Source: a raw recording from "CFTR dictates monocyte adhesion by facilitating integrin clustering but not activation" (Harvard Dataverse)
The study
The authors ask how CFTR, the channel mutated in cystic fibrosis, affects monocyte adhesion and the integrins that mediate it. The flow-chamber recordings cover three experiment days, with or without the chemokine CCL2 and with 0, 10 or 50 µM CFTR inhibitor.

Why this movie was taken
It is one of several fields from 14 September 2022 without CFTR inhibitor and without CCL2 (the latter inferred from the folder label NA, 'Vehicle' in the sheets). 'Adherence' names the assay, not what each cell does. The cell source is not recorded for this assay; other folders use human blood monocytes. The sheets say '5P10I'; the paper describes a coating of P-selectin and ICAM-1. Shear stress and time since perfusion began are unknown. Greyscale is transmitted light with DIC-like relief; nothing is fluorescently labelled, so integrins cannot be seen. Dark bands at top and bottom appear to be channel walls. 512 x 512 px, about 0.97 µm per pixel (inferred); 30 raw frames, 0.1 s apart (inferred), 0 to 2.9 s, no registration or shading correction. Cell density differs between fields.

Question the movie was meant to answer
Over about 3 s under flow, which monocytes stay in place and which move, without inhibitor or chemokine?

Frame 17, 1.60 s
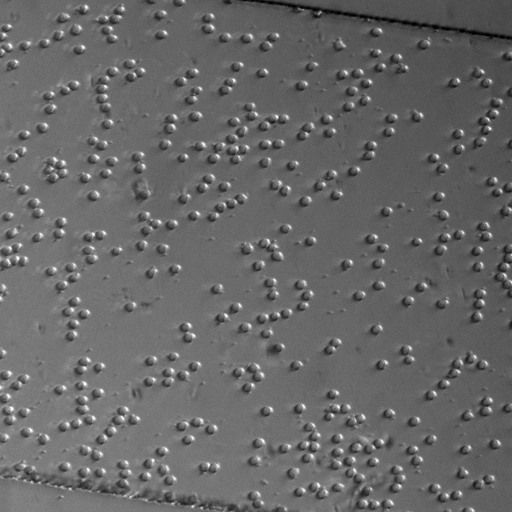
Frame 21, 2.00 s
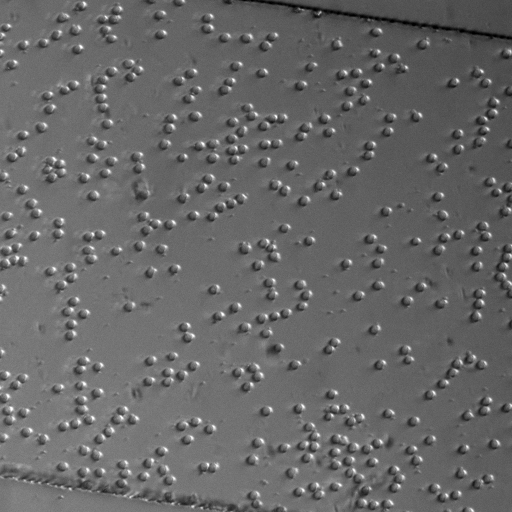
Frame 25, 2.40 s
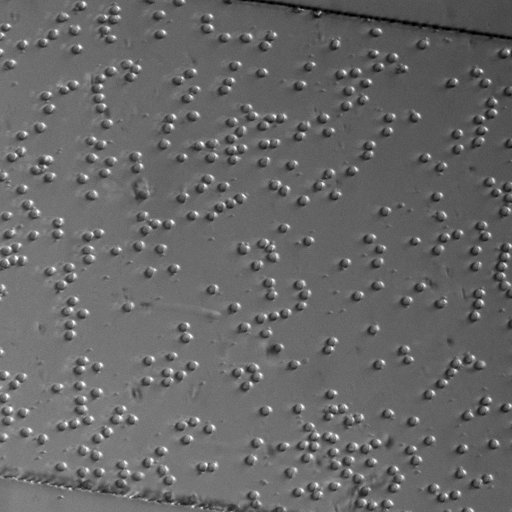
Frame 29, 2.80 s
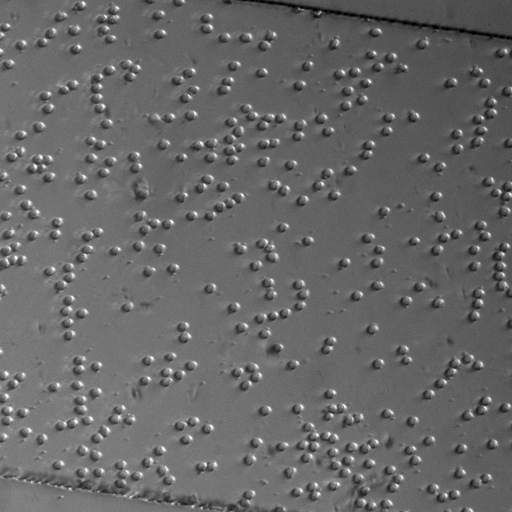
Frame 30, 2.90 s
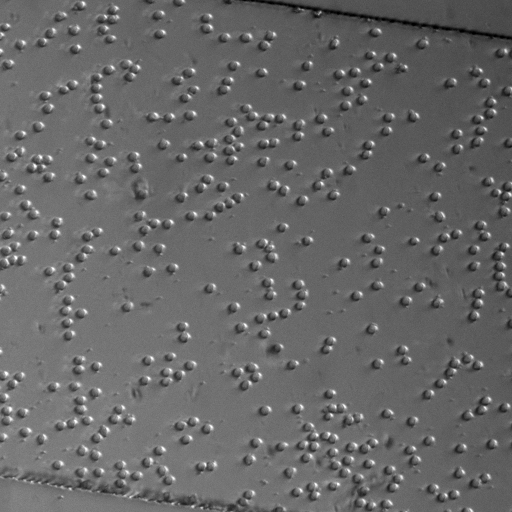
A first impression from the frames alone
A released cell swings sideways and ends directly downstream of its partner, as if on a cell-to-cell tether. Seen: at 2.70 s two cells touch across the flow. At 2.80 s one is blurred and displaced by about 15 µm, several µm of it across the stream toward the upper wall, more than the channel tilt explains. It ends almost in line downstream of its partner. At 2.90 s it is sharper, slightly farther away, and a thin strand spans the gap. Inference: flow alone should carry a freed cell along a streamline, so a sideways swing into line with the partner suggests a pivot on the partner, with load borne between cells rather than only by the floor. Known: rolling leukocytes pull membrane tethers from P-selectin. A load-bearing tether between two bound cells would be another way for a slipping cell to be kept. A single event, at the end of the recording.

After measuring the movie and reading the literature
Slipping cell swings in behind its neighbour
In a flow chamber, a monocyte that lost its place beside a touching neighbour swung round and stopped just downstream of it instead of washing away, as if something linked it to that neighbour; this was seen clearly in one pair here and in two more in sister recordings, and what holds the cell is not known.

What cannot be settled comes first. Nothing is labelled, the movie stops one frame after the swing, and the two direct checks of a tether gave no support: the strand's contrast is ordinary among 195 gaps between cells, and the partner's small lurch is matched at unrelated times.

The movement itself is real. Monocytes roll right to left at about 0.2 px per frame along an axis parallel to the wall. One doublet travels side by side for 27 frames, its centres 10-11 px apart. In frame 28 the lower cell begins to lead; in frame 29 it is smeared along a diagonal and lies 15 px from its partner, almost in line downstream; in frame 30 it is 16 px away and 6 degrees off the flow axis. The smear joins the old and new positions, which argues for one cell caught in transit. These are raw single frames, so averaging did not create it, and neighbours stay put. Projection does matter for the strand, since cell edges and floor marks overlap it.

Isolated slips behave differently: none of 24 moved sideways more than 3.5 px, against 9.0 here. Contact alone can push cells 7 px sideways, but in those cases away from the neighbour's line. A simple flow calculation around a sphere leaves much more offset than was seen, though it omits the floor and shear.

Two of five other movies show a clear counterpart. In field 1 a pair turns slowly through about 90 degrees and stretches apart, with small bodies between the cells, but stops 18 degrees short of alignment. In field 5 a cell swings round a small touching neighbour. Field 6 shows weaker rearrangements, the 50 µM field one ambiguous case and the sparse 10 µM field none. It is not a rule for touching cells: 8 of 28 contact pairings converged by more than 3 px, against 14 of 79 non-contact pairings (p=0.054).

For these three pairs, the favoured reading is a link to the neighbour that holds the slipping cell. A floor tether anchored near the partner remains a serious rival, and tether, direct adhesion and platelet bridge cannot be told apart. The nearest paper opened, PMC4928115, shows load-bearing tethers to the floor with forward microjumps. What may be left as new is a sideways pivot onto a neighbouring monocyte. Leukocyte-leukocyte capture is known from memory, and the source paper's text could not be read, so novelty is modest and provisional.

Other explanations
1. Floor tether anchored beneath or beside the partner, about 25%. For: rolling leukocytes form floor tethers, and lone slips also stop again. Against: the anchor would lie outside the cell's former footprint; lone slips do not swing. No test here separates this cleanly from a cell-to-cell link.
2. Flow or steric contact without a link, about 10%. For: contact alone gives large sideways shifts, e.g. 7.0 px in 50 uM field 6 (x 16, y 208) and 7.1 px in NA field 6 (x 475, y 356), but those widen the offset from the neighbour. Unbounded Stokes flow round a held sphere leaves 8.2 px offset versus 3.0 observed; the model omits floor, shear and cell size. A free cell would not be expected to slow.
3. Bridging platelet or debris, a subtype of the best reading, 15-20%. For: small bodies between cells in fields 1 and 6. Against: none clear in the main pair.
4. Old cell leaves and another arrives, about 3%: the trail in frame 29 argues against it.
5. Recording or tracking artefact, about 2%. Raw single frames, no averaging; neighbours and floor marks stay put.

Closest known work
Nearest opened: PMC4928115 (keyword passages a check, abstract). Mouse neutrophils rolling on P-selectin; breaking one load-bearing tether gives a forward microjump. Same: abrupt slip then hold. Differs: substrate tethers and forward motion; no hits for 'another cell', 'adjacent' or 'cell-cell'. Left as possibly new: a sideways pivot onto a neighbouring monocyte, in 3 clear pairs, with the link itself unproven.
PMC8230032 (keyword passages): tether review; cites DIC imaging of neutrophil tethers to platelets and primary/secondary capture. The passages seen do not describe a swing round another leukocyte.
PMC2185581: tried, not available. PMC9692129 and PMC4474963: not opened.
Memory only, untested: leukocyte-leukocyte secondary capture and strings of cells downstream of adherent cells are established; searches 27, 28, 30, 38 did not return those papers.

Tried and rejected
Strand contrast: average among 195 gaps, many of them cluttered, so uninformative. Partner tug: within its own range. Pooled convergence on contact versus non-contact neighbours: 8 of 28 versus 14 of 79, p=0.054, not established. Automatic jump list has wrong links in clusters and did not pair the field 5 swing with its neighbour, so it is not a rate of swinging. A rearranging cluster in the main movie (x~40, y~150, frames 22-26) is not counted: several cells move at once. The second field 5 event is not counted either. Correction to my first version: the field 5 cell swung round the small cell it was already touching, not a different neighbour, and field 6 is now counted as weak.

